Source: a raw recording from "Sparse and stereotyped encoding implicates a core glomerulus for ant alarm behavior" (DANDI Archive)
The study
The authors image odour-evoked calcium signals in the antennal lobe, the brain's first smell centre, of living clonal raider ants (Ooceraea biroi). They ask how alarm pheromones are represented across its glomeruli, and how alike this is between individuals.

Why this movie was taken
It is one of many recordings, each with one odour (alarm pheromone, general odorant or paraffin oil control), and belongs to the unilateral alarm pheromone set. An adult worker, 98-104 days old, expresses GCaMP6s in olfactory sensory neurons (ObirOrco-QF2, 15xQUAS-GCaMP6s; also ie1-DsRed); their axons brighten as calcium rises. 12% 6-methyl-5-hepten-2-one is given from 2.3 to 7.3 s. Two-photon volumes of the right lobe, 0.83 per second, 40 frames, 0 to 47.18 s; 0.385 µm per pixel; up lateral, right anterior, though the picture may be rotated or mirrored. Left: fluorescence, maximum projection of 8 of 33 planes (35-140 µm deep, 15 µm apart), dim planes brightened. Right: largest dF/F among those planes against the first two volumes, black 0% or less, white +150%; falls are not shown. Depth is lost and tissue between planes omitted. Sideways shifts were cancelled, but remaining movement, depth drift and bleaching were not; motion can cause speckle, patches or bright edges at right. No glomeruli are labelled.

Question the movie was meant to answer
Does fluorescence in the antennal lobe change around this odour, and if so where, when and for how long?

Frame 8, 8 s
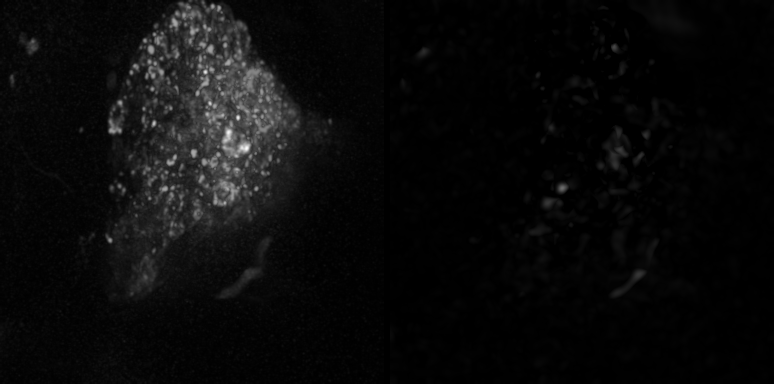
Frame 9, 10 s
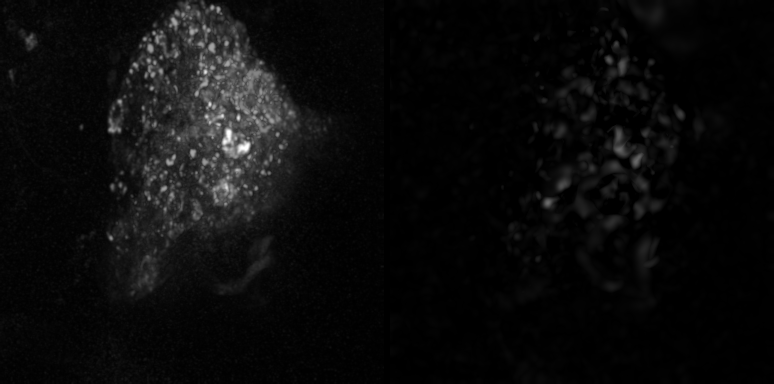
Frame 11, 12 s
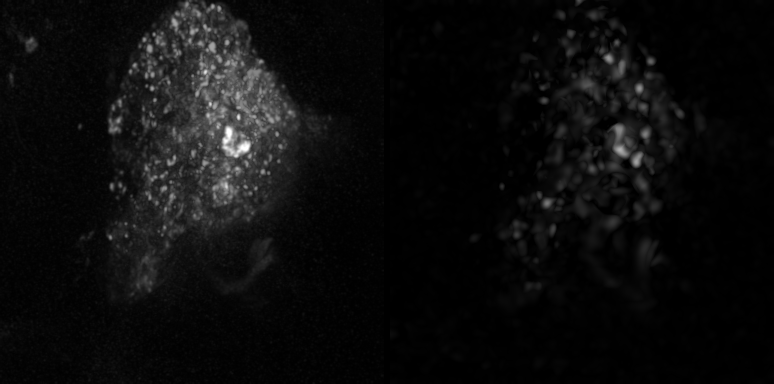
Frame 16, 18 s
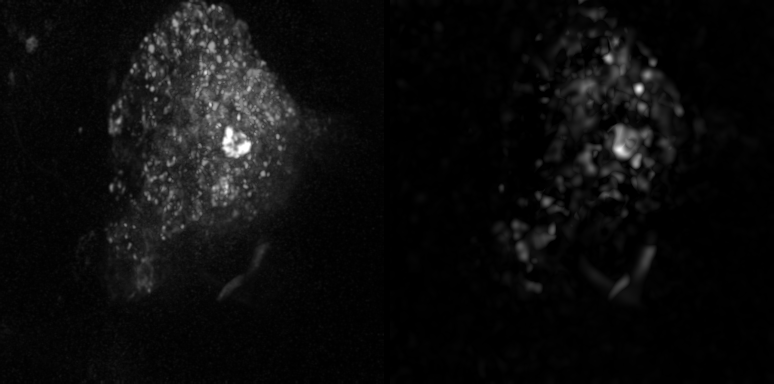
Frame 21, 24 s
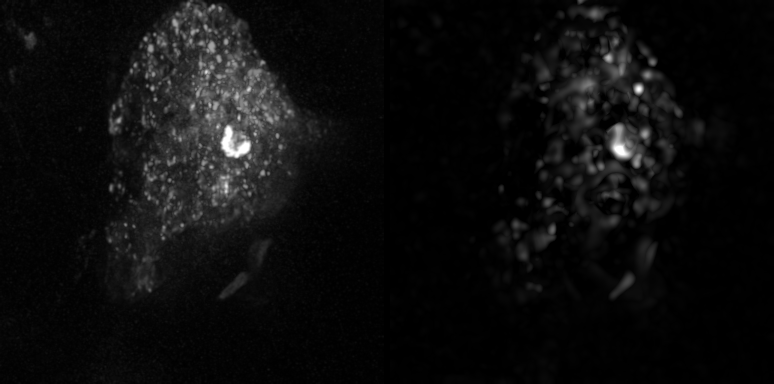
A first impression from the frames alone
One glomerulus holds presynaptic calcium for about 39 s after a 5 s odour, with no clear decay. Frames: the profile rises at 8 s, plateaus from about 17 s and is still raised at 47 s. When the surroundings fall to about 3%, it keeps about 36% at 34 s and about 33% at 47 s, against 1 to 2% at 6 to 7 s. Those two similar states 13 s apart suggest almost no clearing. Known: GCaMP6s normally decays within seconds, so sensor kinetics alone should not hold the signal this long. Inference: axons may keep firing, ketone may linger at the antenna or on its receptor, or calcium extrusion may be slow. A persistent input line could keep an alarm state going after the plume has passed. A lasting depth offset restricted to this profile is not fully excluded.

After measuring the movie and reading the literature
One ant smell channel stays lit after odour
After a five-second puff of one ant alarm odour, a single relay station for smell in the ant's brain stayed brighter than before for at least 39 seconds, clearly in two of three ants and weakly in the third, but whether the nerves keep firing or the odour itself lingers cannot be told from these movies.

A glomerulus is where sensory axons of, as a rule, one receptor type meet in the insect's first smell centre. What could not be tested comes first: no oil trial, odour sensor, spikes or full depth stack was available, so the cause is open.

What is seen: after a 5-s pulse of 6-methyl-5-hepten-2-one one rounded profile is flat through frame 7, rises at frame 8 (8.5 s) and is still raised at the end, 47.2 s. Much of its tall plateau (mostly 72-106%) is inflated by a tissue shift: surroundings rise too. But at 34 and 47 s the tissue resembles its pre-response state (r 0.88 and 0.85 to frame 6) and the profile reads 38 and 41%, not 2%; frame 10, similar again, reads 42%. Raw fluorescence there is 57% up, while equal patches average 10% down with none above 12% up. Persistence is therefore shown in this movie; its full size and slow climb are not.

Across movies it is clear in 3 of 4 recordings with this odour, from 2 of 3 ants. A blind search of late raw frames finds the hottest patch at the same relative place in all three. In the same-ant repeat it is 84-118% at 30-35 s, but the trace declines afterwards. In a second ant it is about 85-105% to frame 37, with surroundings at 2-4%. In the third ant the strongest spot is elsewhere and decays, tau about 32 s; a patch at the corresponding place is only 20-25% in the last two frames, and I noticed it afterwards. The same ant given 4-methyl-3-heptanone has no focal rise there, but the dose was lower (0.75 against 12%) and movement worse. A hexanol response in another ant and glomerulus falls with tau about 14 s, so the sensor can report a decline.

Projection, largest-dF/F display and a two-frame baseline can make patches and inflate the plateau. They are unlikely to make one spot at one place in three recordings, yet only the 33 original planes can close this.

Continued drive at the antenna is my best account (0.72): lingering odour slightly ahead of slow release from the receptor. In flies particular odours keep particular receptor neurons firing long after a half-second pulse (PMC4735300). Slow calcium removal is not excluded. A lasting alarm state is speculation. What is left as new is an ant, alarm-odour case. The source paper could not be opened and probably plots this time course. An odour sensor with sensillum recordings, oil trials and minutes of imaging would decide it.

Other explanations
1) Movement, depth offset or the processing makes the lasting brightness: 0.06 for persistence; very likely it inflates the size. Against: matched frames, raw patch null, same place found blind in 3 recordings, no focal spot in the same-ant 4-methyl-3-heptanone movie, which moves more. For: glomerulus readings follow the surroundings (82% of frames' variance), matched r is only 0.65-0.88, and falls are hidden at right.
2) Slow calcium removal or store release in these axons without continued firing: 0.13. No test separates it from firing.
3) GCaMP6s kinetics, buffering or saturation: 0.05. Against: hexanol decline, tau about 14 s, but in another ant and glomerulus.
4) Spontaneous or light-driven drift of the glomerulus: 0.04. Against: onset near 6-8 s in two recordings of this ant; flat ratio with 4-methyl-3-heptanone. The oil trial that would settle it was not available.
5) Signals arriving at the terminals from within the brain: not tested, in the remaining probability.

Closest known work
Nearest opened: PMC4735300: half-second pulses of certain odorants make particular fly receptor neurons (Or42b, Or22a, Or85b) fire long after, up to minutes for some; odour- and receptor-specific. Same: one input channel outlasts a brief pulse. Differs: fly, spikes, known receptors, not an alarm pheromone. Left as new: an ant, an alarm odour, one glomerulus at a repeatable place; continued firing is not shown here.
PMC5960692 (opened): prolonged post-odour calcium in fly receptor axons, odorant-specific, for seconds. Differs: fly, different odours, mostly about memory of odour identity.
PMC11265976 (opened): same ant line and method; 3-hexanone response in PGb declines more slowly in old ants. Differs: its odour panel lacks 6-methyl-5-hepten-2-one.
PMC3226658 (abstract only): fly receptor-axon calcium depends on odour duration.
PMC12758820 (abstract only): delivered concentration varies with evaporation and device.
PMC9941220 (opened by word search): clonal raider ant alarm pheromone; the searched name of this compound was not matched.

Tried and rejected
Rejected as a full account: depth offset (matched frames, raw patch null, blind search); repeated frames (smallest mean adjacent difference 2.97 grey levels). 
Measurements against the reading: a straight-line fit to the surroundings explains 83% of post-odour variance in the main movie, with intercept 1.4% and trend +0.96 %/s, so most fluctuation follows tissue state; fit collinearity and matched frames argue against it as the whole story. In the same-ant repeat the trace falls late. In rec_15992067 the strongest spot decays and the corresponding patch is weak. In the same-ant contrast movie the right panel rises late at the site with the surroundings.
Could the making of the picture produce it? Maximum projection of 8 of 33 planes can swap in other tissue when depth changes; right panel takes the largest dF/F, hiding falls; baseline is two frames; left gamma was undone only approximately. These can produce the patchy rise and the excess of the plateau, but do not easily give one blind-found spot at one place in 3 recordings with quiet surroundings. Original planes were not available.
Found after the fact: the weak patch in rec_15992067. Earlier wording corrected: the count is 2 of 3 other same-odour movies, and the straight no-decay claim is narrowed. Two last literature searches did not run, allowance spent.

